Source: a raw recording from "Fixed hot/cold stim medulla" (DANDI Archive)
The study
The authors image calcium by two-photon microscopy in live larval zebrafish while the water flowing past is warmed and cooled, asking how neurons of the medulla represent hot and cold.

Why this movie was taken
It is one of many planes recorded one after another, each during its own run of the same temperature sequence; it was not chosen for what it shows and may be uneventful. Fish 62, 5 days old, nac -/-, Elavl3-H2B:GCaMP6s; plane index 3, aimed at the medulla, though neighbouring regions may be included. The indicator sits in neuronal nuclei: each small spot is a nucleus, brighter when its neuron is active. One grey panel, 171 frames, each a 6.3 s average of 15 raw frames, 0-1068 s; 0.893 µm per pixel. Approximate temperatures: 24.6 °C until 43 s, 20.7 by 86 s, 24 at 113-143 s, 28 at 172-202 s, 31 by 229 s, held to 319 s; 21.1 by 423 s, 19.4 by 508 s, 23.9 by 558 s, 25.2 by 636 s, 30 at 677-767 s, 26 by 820 s, 24.3 by 884 s, 20 at 934-979 s, 26.4 by 1023 s, 25.4 by 1056 s, 26.4 at the end. Averaging hides fast events; speckle is noise; focus may drift; motion and bleaching are uncorrected; orientation may be rotated or mirrored.

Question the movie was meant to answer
Does nuclear fluorescence change with water temperature, and if so, where and when?

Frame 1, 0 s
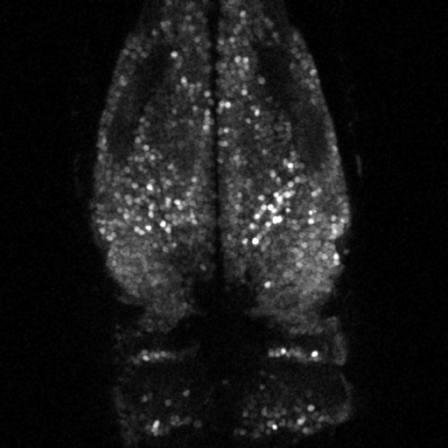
The larval medulla is filmed in horizontal section, probably with the spinal cord beyond its tapering end. The dark midline divides the two halves, and the elongated dark areas in each are probably neuropil, where axons and dendrites synapse and nuclear GCaMP6s is absent. The densely packed bulges at the opposite end are probably cerebellar granule cells; the nuclei beyond them, across dark gaps, may be rostral cerebellum and tectum.

In other larval zebrafish work, trigeminal and somatosensory neurons carry temperature signals into the hindbrain, where some cells follow warming or cooling and others the rate of change, before premotor circuits adjust swimming. When a neuron fires, calcium entering through voltage-gated channels reaches the nucleus and brightens H2B:GCaMP6s, which fades over seconds. The warming and cooling runs will test which neurons track heat, cold or change, and whether their responses repeat.

The fish is now at its 24.6 °C baseline. Most nuclei are dim, while bright ones cluster in the medulla next to the cerebellum, with an oblique row stronger on one side. These neurons may be tonically active or simply express more indicator, and a slight tilt could explain the asymmetry. No temperature response can be judged yet.

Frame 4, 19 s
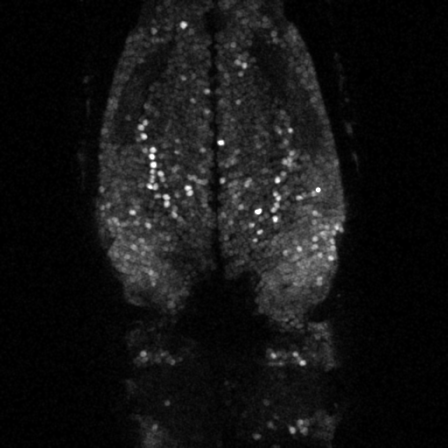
The sampled tissue is shifting to another depth, so these changes cannot be read as neurons switching on or off. The water is still at 24.6 °C, yet the medulla's outline narrows, many tectal nuclei at the far end disappear, and whole sets of bright nuclei are replaced by others at the same time. Activity can brighten or dim a nucleus but cannot reshape the tissue around it. Most of the shift occurs by 13 s, and the same cells remain recognisable at 19 s.

The new level cuts through a chain of bright nuclei along each side of the medulla, medial to the neuropil, making the one-sided row seen at the start more likely a product of tilt. In other larval zebrafish work, hindbrain neurons of shared type and transmitter form longitudinal stripes; these chains may be such columns. Their steady brightness from 13 to 19 s fits tonic firing or high indicator expression, though scan onset may also have excited some cells. The usable baseline probably starts here.

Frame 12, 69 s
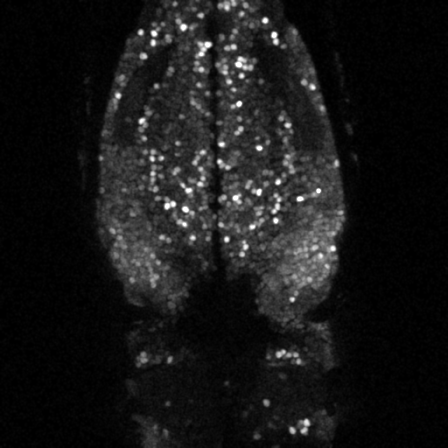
Cooling recruits neurons across both halves of the medulla, first in a brief burst and then more strongly. From 19 to 38 s, at steady temperature, the population stays quiet. As cooling begins at about 43 s, the tissue blurs at 44 s, probably because the fish moves. By 50 s many nuclei brighten in the rostral medulla near the cerebellum, with some at the caudal edges. Most of this burst fades by 57 s. By 63-69 s a larger group shines along the midline, toward the spinal cord and at the edges, and rostral cells brighten again. The outline and neuropil are back in place, so this looks like calcium entry, not another large depth shift.

The first burst may signal cooling onset or the movement; the second may reflect sustained cooling or renewed motor drive. The lull between them argues against one slow nuclear calcium rise. One cooling ramp cannot separate cold, cooling rate and behaviour.

The lateral chain on one side was already dimming before cooling, which weakens the tonic-firing reading there and favours recovery from excitation at scan onset.

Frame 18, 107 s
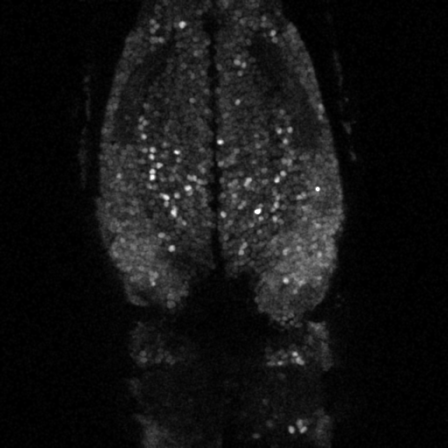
Medial medullary neurons fire together again during cooling, then quieten as the water rewarms. At 75 s many caudal, paramedian and edge nuclei dim while rostral parts of the lateral chains and many putative cerebellar granule cells brighten. At 94 s much of the 69 s pattern returns, about 25 s after the first, then disappears by 101 s. The recruited nuclei are mostly visible as dim spots in the same places between these bursts, and the tissue is nearly level from 69 to 94 s. This fits repeated calcium entry in one population, perhaps with repeated swimming, better than different cells entering the plane. Slight axial movement could still add to it.

From 94 to 107 s granule cells, lateral chains and many medial nuclei fade as the water leaves its 20.7 °C minimum and rewarms. This probably includes real calcium decay as cold drive, cooling-rate drive or motor activity ends. However, the medullary and tectal outlines begin to narrow in the same seconds, so the section is also drifting and some cells may simply leave it. The few scattered rostral medullary nuclei that brighten at 107 s are therefore weak candidates for warming responses.

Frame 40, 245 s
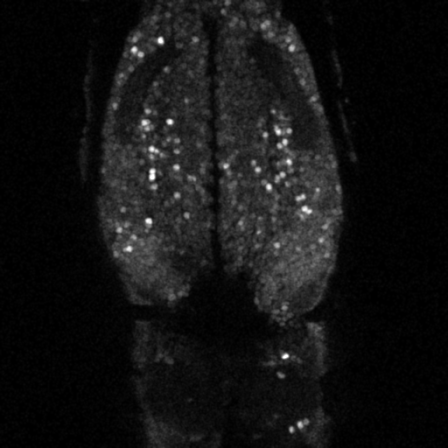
Warming leaves the medial medulla quiet, while neurons at the caudal edges respond slowly to heat. At 157 s, during the fast rise to 28 °C, the tissue streaks along the body axis, and caudal and edge nuclei brighten for about 10 s. This is probably a movement with a short burst of activity. By 176-182 s the medial medulla is quieter than at 24 °C.

Caudal edge nuclei appear briefly near 200 s, then brighten on both sides by 245 s, once the water has reached 31 °C. Individual cells rise from near background beside neighbours that hold their places, which makes them good heat candidates, perhaps driven by high absolute temperature.

The lateral chains are harder to read. The chain on one side strengthens by 119 s, near 24 °C, and again at 176-200 s, while the other changes less. The outline also narrows from 101 to 119 s and again to about 190 s, so the section is sinking or tilting and may be cutting more of that chain. Ongoing motor output or high expression could explain these cells as well as heat.

Putative granule cells decline from the 24 °C plateau and are mostly dim by 245 s. The 107 s warming candidates vanish during the drift and cannot be followed.

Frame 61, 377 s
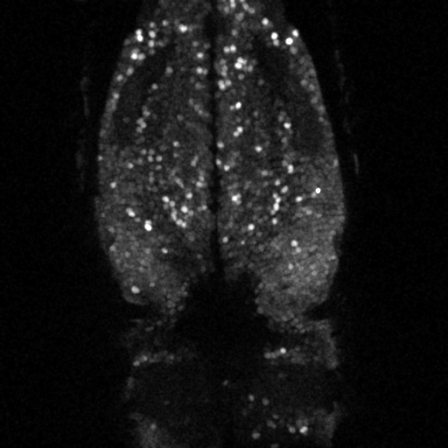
Cooling is recruiting medial medullary neurons again, this time while the water is probably still no colder than baseline (about 25-26 °C at 377 s, if the ramp is roughly even). This favours sensitivity to falling temperature over a fixed cold threshold, although motor drive remains possible. During the 31 °C hold the medial medulla near the spinal cord stays quiet. A few paramedian nuclei there brighten at 333-352 s, first on one side, and many more join on both sides by 377 s. The section is not fixed: its outline widens gradually from about 190 s and faster from about 358 s, so a slow depth drift adds cells by 377 s. At 345-352 s, however, the level is close to that before the first cooling, when these neurons were dimmer, so the early rise is better evidence of calcium entry.

The lateral chains dim gradually from 264 s, before cooling, then weaken further. Adaptation could explain this, with the drift contributing.

The caudal edge nuclei that rose with heat stay bright into cooling, and some strengthen. A slow response to heat that outlasts the stimulus could do this. Other edge cells join by 377 s, so the group is mixed.

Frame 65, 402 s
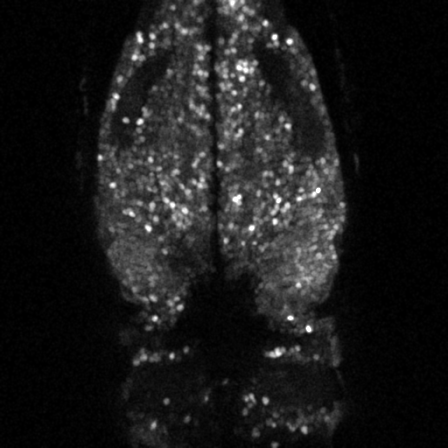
The cooling-recruited population stays active as the water passes below baseline (about 23 °C at 402 s, if the ramp is even), then a far broader group joins in. From 377 to 396 s, many of the same paramedian and rostral medullary nuclei persist while individual cells flicker. This supports sustained activity, although it does not exclude the depth shift suspected at 377 s.

At 396 s putative granule cells light up on one side of the cerebellum, with the medulla little changed. By 402 s that cluster has partly faded, while many dim nuclei brighten along both sides of the midline and through the rostral medulla. In other larval zebrafish work, granule cells carry motor and sensory signals, so this sequence could reflect a swim or turn, or a cold-driven volley.

Streaky tissue and new nuclei at the cerebellar margin at 402 s suggest movement or tilt, so only part of that jump is probably calcium entry. Whether it outlasts this frame will help decide.

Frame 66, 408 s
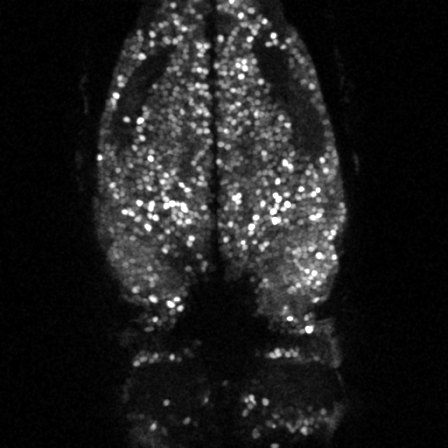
The broad recruitment suspected at 402 s is real: within one frame, neurons throughout both halves of the medulla load with calcium. Rostral medullary clusters next to the cerebellum become brightest, while hundreds of dimmer nuclei appear along the midline and toward the spinal cord. Nuclei already bright at 402 s keep their places, including the lateral neuropil-edge cells and the paramedian cluster, and the neuropil, outline and tectal nuclei barely change. A depth shift or brighter illumination should have altered those too. The small shift came between 396 and 402 s; from 402 to 408 s the tissue stays level, although recovery from motion blur may sharpen some cells.

Putative granule cells also brighten, most strongly on one side. The water is cooling smoothly (about 22.5 °C if the ramp is even), so such a sudden, near-global jump looks less like a graded cold code than a vigorous swim or arousal event, perhaps triggered by cold. The streaking at 402 s fits movement at its onset, with slow nuclear calcium accumulating afterward.

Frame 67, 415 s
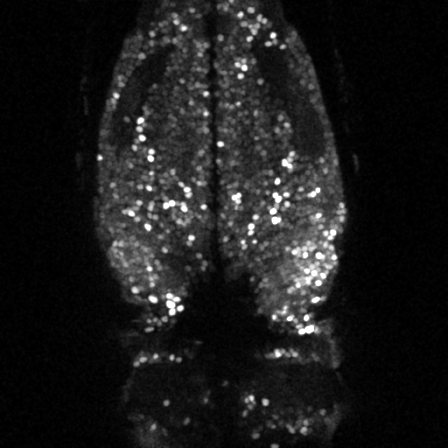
The broad volley is ending: calcium drains from most of the neurons it recruited, while a smaller set stays active. Hundreds of nuclei along the midline and through the caudal and rostral medulla dim together within one frame, yet the outline, neuropil and surviving bright nuclei hold their places. Such a fast fall fits nuclear GCaMP6s decay after a brief drive, and since the water is still cooling smoothly (about 22 °C), it supports a swim or arousal event over a graded cold code.

Paramedian and rostral clusters persist, probably because their drive continues. Several neuropil-edge cells in the lateral chains hold or brighten, which weakens the 245 s reading of these chains as heat neurons.

Putative granule cells keep rising as the medulla falls, strongly on one side and in a smaller medial group on the other. They may be receiving prolonged motor or sensory input, but one frame cannot separate that from slower calcium handling.

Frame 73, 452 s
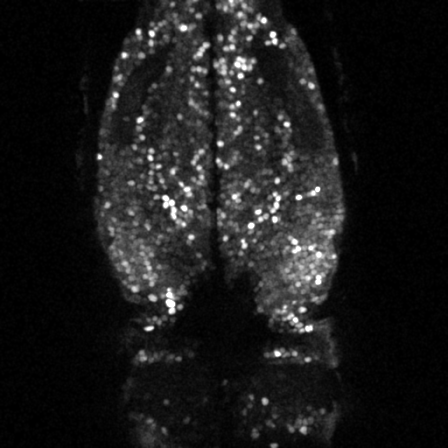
The medulla stays in sustained activity as the water slowly cools from about 21.1 to 20.6 °C, and its medial neurons fire in repeated bursts. The paramedian columns and caudal clusters brighten at 427 s, largely fade by 440 s, and return almost cell for cell at 452 s. Between bursts the same nuclei remain as dim spots, and the tissue level is nearly the same at 440 and 452 s. This favours calcium loading one ensemble about every 25 s over different cells rocking into view. It repeats the interval seen at 69 and 94 s and could reflect swim attempts or a slow hindbrain rhythm driven by cold.

Lateral-chain and putative granule nuclei dim as the medial cells brighten. Reciprocal inhibition could do this, but a small tilt may contribute.

The many dim medullary nuclei of 415 s are fainter at 440 s, supporting a real, decaying volley, while the lateral chains persist. A rostral medullary group on one side is stronger at 446-452 s than at 421-427 s, a candidate for sustained cold drive. Granule cells remain bright on both sides throughout, so their input has lasted well beyond the volley.

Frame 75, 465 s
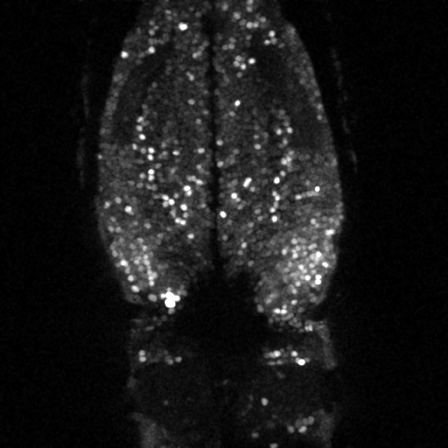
The brain shifts to another level as the medial burst ends, so the apparent quieting of the medulla is weak evidence for neurons switching off. From 452 to 465 s, paramedian and caudal nuclei fade together through 459 s. Some tectal nuclei disappear, a second row appears in the tissue just beyond the cerebellum, and the tectal outline narrows, which supports a real change of level. This is not simply a return to the 440 s state, where the outline was wider. Some of the fade is probably calcium decay, as it was between 427 and 440 s, when the level changed less.

The lateral chains stay bright on both sides at about 20.3 °C, if the ramp is even. Either they remain active in the cold or express more indicator; both argue against heat-specific cells. Putative granule cells also stay bright on both sides, as does a small medial cerebellar cluster, so they are not simply following the medial bursts.

Rostral medullary clusters dim partly, so the sustained cold drive proposed at 452 s remains unproven, because this fall may be calcium decay or the depth change.

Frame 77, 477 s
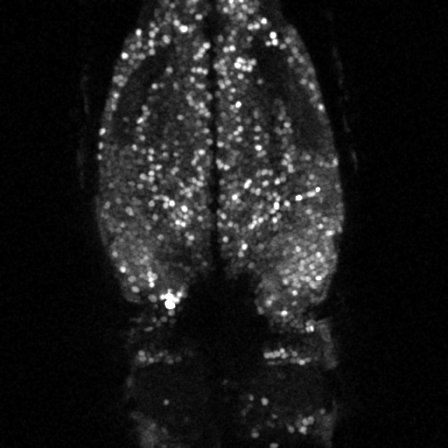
A movement is probably accompanied by renewed recruitment of medullary neurons. At 471 s the tissue is streaked along the body axis, and by 477 s many sharp nuclei line both sides of the midline, with more at the rostral medulla and the caudal edges. The outline, neuropil, brightest medial cerebellar cluster and several bright medullary nuclei stay in place, so calcium entry is plausible. The blur-then-recruitment order echoes 44-50 s and 402-408 s and fits a swim or struggle.

This burst again comes about 25 s after the last one, and it involves many of the same cells although the section now sits at a different level from 452 s. A recurrent motor or premotor ensemble therefore explains it better than a plane swinging back. Lateral-chain nuclei dim on one side as the medial cells brighten, and putative granule cells do so on the other; a small tilt may contribute.

Water is drifting slowly to about 20 °C, too gradually to explain this jump by graded cold coding alone. The edge cells active here need not be those that responded to heat, because neighbouring cells at the edge behave differently.

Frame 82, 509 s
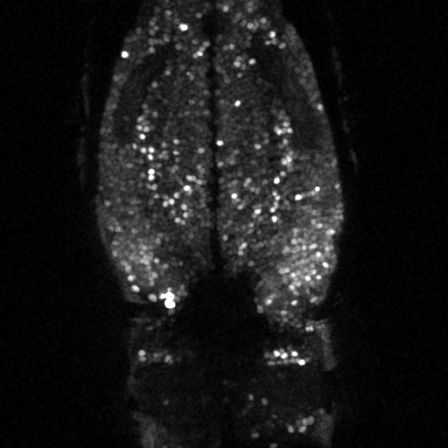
The medial medulla fires one more burst near the 19.4 °C minimum, while other populations stay active throughout. Caudal, paramedian and edge nuclei fade by 484-490 s, return together at 496 s and retreat by 509 s. The section hardly changes level between 490 and 496 s, and the recruited nuclei can be seen dim in the same places beforehand, so this is probably recurrent calcium entry after about 19 s. There is no strong streaking like that at 471 s, so an obvious movement is not required, although slight softening at 490 s cannot exclude a small one.

A nucleus beside the midline regains its brightness by 484 s and stays bright between and during bursts, so its neuron is driven differently from the bursting cells. A small medial cerebellar cluster also stays bright.

At roughly matched levels, lateral-chain nuclei are stronger at 503-509 s than at 484-490 s. This further weakens heat selectivity and makes some of them candidates for cold drive, although imperfect matching could contribute. Putative granule cells remain bright on both sides, consistent with lasting cold-associated input. The medial cells' silence between bursts at the coldest water shows no simple cold-level code.

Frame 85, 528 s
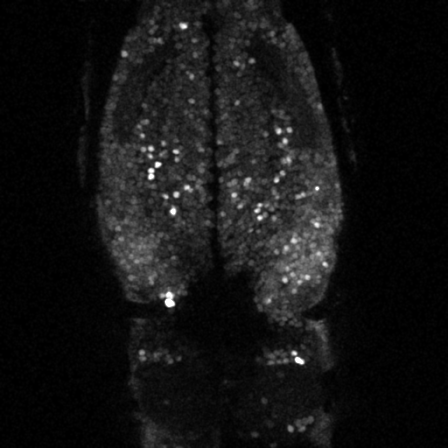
Rewarming is accompanied by a gradual quieting of much of the medulla and cerebellum, probably as drive built up in the cold fades. From 509 to 515 s, while the section is still level, medial neurons and the putative granule cells of one side already dim, which fits calcium decay. By 528 s, as the water climbs to about 21 °C if the ramp is even, the decline has spread to many lateral-chain nuclei, neurons near the spinal cord and granule cells on both sides. No new medial burst appears on the recent 19-25 s schedule. The outline narrows after 515 s, however, so the section is drifting and some of this later loss is cells leaving it.

The decline resembles the one during the first rewarming at 107 s, when the outline narrowed too. The repeat supports a response to the end of cooling, but it also repeats the drift. The midline nucleus that stayed bright through the 490s fades as the section moves; since it was bright at 19 s, before any cooling, it is a poor candidate for cold drive.

A few rostral medullary neurons brighten on both sides by 521 s and stay bright at 528 s. They may respond to warming, but the similar candidates at 107 s could not be followed.

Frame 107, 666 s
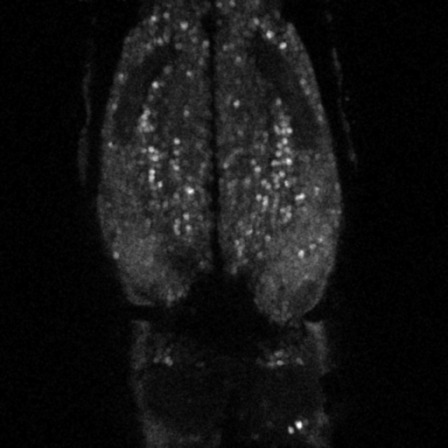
The medulla settles into a quiet state near baseline, and fast warming then brings a movement rather than a clear heat response. From 553 to 641 s, as the water eases from about 23.5 to 25 °C, a core of lateral-chain nuclei stays bright on both sides while medial neurons flicker. At 553-578 s this pattern closely repeats that seen at about 182 s in 28 °C water, with the section at a similar level. The chains therefore follow the level of the section, tonic activity or indicator expression better than heat.

Putative granule cells on one side brighten briefly near 560 s, then dim steadily through 666 s.

By 666 s (about 28-29 °C if the ramp is even), more nuclei stand out along the neuropil, chiefly on one side, but they are not brighter than at 553-578 s. Nuclei are streaked or doubled along the body axis, and the pattern resembles the streaked tissue at 226 s, so movement probably explains much of it, including the new rostral medullary nuclei. The individual caudal edge cells that rose in the first heat hold are still dim.

The warming candidates from 528 s also look doubtful: several fade by 553 s, and one reappears at 572-622 s, more like intermittent activity than temperature tracking.

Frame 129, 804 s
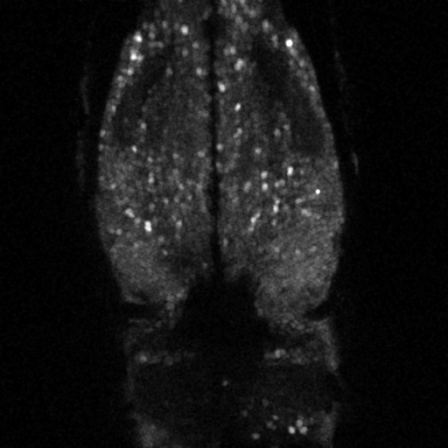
The second heat hold recruits the caudal edge neurons again, making them the best heat candidates. Individual nuclei that were bright in the first hold are still dim at 666 s, begin to rise by about 685 s as the water nears 30 °C, strengthen to 735-779 s on both sides and remain bright into cooling. Most of the same cells were near background in water of 19-21 °C and at baseline, including when the section lay at a comparable level, so a depth shift does not easily explain them. The lag fits slow integration of heat; other edge cells that joined the cold bursts are a separate group.

The lateral chains stay bright in sharp tissue at 697-735 s, but no brighter than near 24 °C at 553-578 s, so they add little evidence for heat coding. They weaken by 760 s, before cooling, and some cells recover at 779 s, so fluctuation or a small tilt may contribute.

The tissue streaks at 773 s, and several medial neurons brighten by 779-792 s as cooling starts, echoing 333-352 s. The outline widens over the same frames, and by 804 s (roughly 27 °C) streaked nuclei indicate another movement. The chain loss and new midline cells are therefore weak evidence for a cooling response.

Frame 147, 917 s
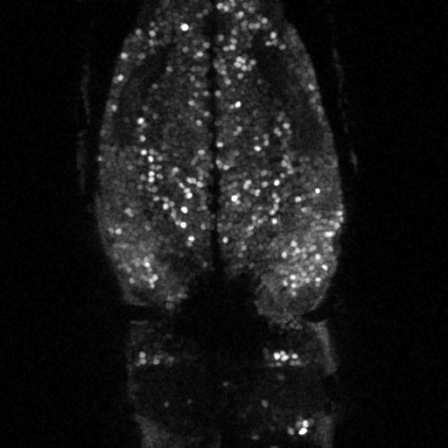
Medullary neurons fire in short bursts during slow cooling, then faster cooling recruits them with the putative granule cells. At 810 s, just after the streaking at 804 s, nuclei brighten across the rostral, midline and caudal medulla, then mostly fade by 823-842 s. A smaller burst follows at 867 s. Movement followed by recruitment again suggests a swim or struggle; water at about 26.5 °C shows that real cold is not required. Between bursts, as the water eases to 24.3 °C, the medial medulla becomes quieter.

Fast cooling begins at about 884 s. At 911 s nuclei brighten along the midline, near the spinal cord and in the rostral medulla, and many remain bright at 917 s (roughly 21.5 °C if the ramp is even). This echoes earlier cooling runs and favours sensitivity to cooling rate, although a colder threshold or motor drive could also contribute.

The granule cells rise stepwise, faintly by 861-880 s, then strongly on one side and more weakly on the other by 917 s. They were dim in the heat and brighten as the water leaves it, so they may follow cold more steadily than the medial cells.

Caudal edge nuclei fade between 823 and 880 s, supporting slowly decaying heat drive, and lateral-chain nuclei brighten in the cold again, against heat selectivity.

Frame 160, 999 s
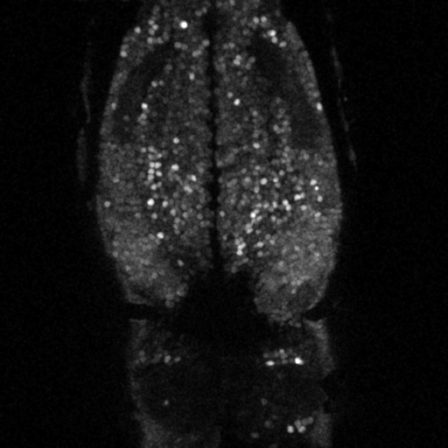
Medial neurons keep bursting as the water reaches 20 °C, then quieten, while putative granule cells and the lateral chains stay active longer. Midline and caudal nuclei rise to a peak at 936 s, fade by 949 s, and rise again at 961 s, just after streaking at 955 s. These bursts come 25 s apart, as they did in the earlier cold, and the tissue level is unchanged from 955 to 961 s. Repeated calcium entry, probably linked to movement attempts, fits better than rocking alone, although a small tilt may accompany some bursts.

At the better-matched 917, 942 and 974 s planes, midline medullary nuclei and caudal cells near the spinal cord fade, while granule cells stay bright on both sides, strongest on one side at 942 s. This favours cooling-rate or adapting responses in the medial cells and a longer cold-associated drive to the granule cells.

By 986 s, as rewarming begins, medial nuclei and granule cells dim at nearly the same level, consistent with decaying drive. At 999 s (roughly 23 °C), many chain and medial nuclei are replaced, including a new oblique group beside one cerebellar half. Tectal and cerebellar cells change and the outline narrows, so this is probably mostly a depth shift, not warming-driven recruitment.

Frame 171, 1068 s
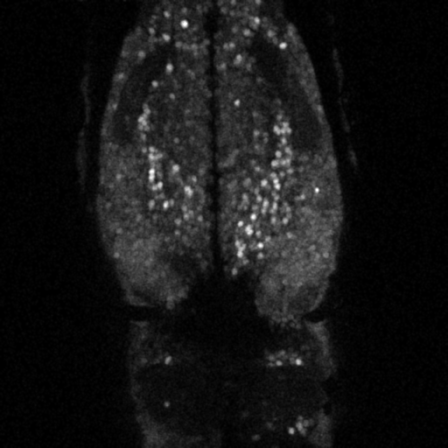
Rewarming again leaves the medial medulla quiet, echoing 107 and 528 s and fitting decay of cooling-related drive. The outline has also narrowed, as in both earlier rewarmings, so part of this quieting may be the section drifting. After streaking at 1005-1011 s, the tissue returns by about 1018-1024 s to a steadier plane. There, at about 25-26 °C, few medial nuclei are bright through 1055 s, while the core lateral-chain cells persist on both sides. These cells stay bright across hot, cold and near-baseline water, so tonic activity or high indicator expression fits better than a temperature code.

Putative granule cells brighten a little to about 1043 s, then partly fade, with the outline stable. They stay far dimmer than at 942 s, so this small flicker, perhaps motor or from the slight cooling toward 25.4 °C, does not undo their association with cold.

At 1068 s rostral medullary clusters and more chain nuclei appear, but granule cells vanish, nuclei are streaked along the body axis and tectal cells change together, so this is probably mostly movement and another depth shift; the water has warmed by only about 1 °C. The recording's best candidates are the medial cooling-related bursts, the granule cells' cold-associated activity and the slower caudal-edge heat responses.

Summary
Temperature signals are known from other work to reach the hindbrain through sensory neurons. Firing then loads nuclei with calcium and brightens H2B:GCaMP6s. Here, medial medullary neurons near the midline and spinal cord brightened during cooling (50-94, 339-496 and 911-961 s) and quietened around rewarming (by 107, 528 and 1024 s). In the cold they often fired in bursts 19-25 s apart, with the same nuclei brightening and dimming in place. At 402-408 s neurons across both halves loaded with calcium almost together, then largely recovered by 415 s, probably a swim or arousal event. Putative granule cells were dimmest in heat and brightest in all three cold periods. Caudal edge neurons rose slowly in both heat holds and faded late in cooling. Lateral-chain neurons stayed bright in heat, in cold and near baseline, so tonic activity or high indicator expression fits their core better than heat coding. The section also drifted slowly: it narrowed with each rewarming and widened again later, so some apparent changes were different cells entering the plane.

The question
Yes, in particular populations, although movement means temperature is not proved to be the only cause. Comparing hot, cold and near-baseline frames with the section at similar levels, medial and rostral medullary cells and granule cells are brighter below 22 °C, granule cells are dimmer above 28.5 °C than near baseline, and the lateral chains are no brighter in heat than near baseline. A few paramedian nuclei brighten at 339-352 s, before water falls below baseline, which favours falling temperature over a fixed cold threshold for them. Individual caudal edge nuclei respond in both heat holds (from 245 and from about 685 s), remain dim near baseline and mostly dim in the cold, and decay slowly: good heat candidates. Two companion recordings, another plane of this fish and a second larva whose section drifts less, also show the medulla brightening in all three cold periods. What remains unresolved is whether the medial bursts carry temperature itself or swimming evoked by cold; streaked tissue came just before several of them (44, 402, 471, 804 and 955 s).

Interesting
1. Near-global volley (402-415 s). Its abrupt spread and fast decay, with the final jump at an unchanged tissue level, suggest a brainstem-wide motor or arousal state, perhaps triggered by cold. I am fairly confident it is calcium, less so of its cause. Tail recording and faster volumetric imaging, with cooling at different rates, could test this.

2. Repeating medial bursts in the cold. Peaks at 69 and 94 s, at 408, 427, 452, 477 and 496 s, and at 911, 936 and 961 s recruit many of the same cells while lateral chains and granule cells often dim. This could be a slow premotor rhythm or repeated escape attempts. A small tilt accompanies some bursts, but others begin with no measurable change of level. Motion-corrected volumes with tail tracking, then paralysis with fictive motor recording, would separate these.

3. Opposite, slow temperature signals. Caudal edge neurons rise in heat and outlast it, while putative granule cells brighten in the cold and persist between medial bursts. The responses repeat, so I am moderately confident of them; the cell identities are guesses. Markers for granule cells and transmitter type, with a calcium-independent nuclear label, would test this.

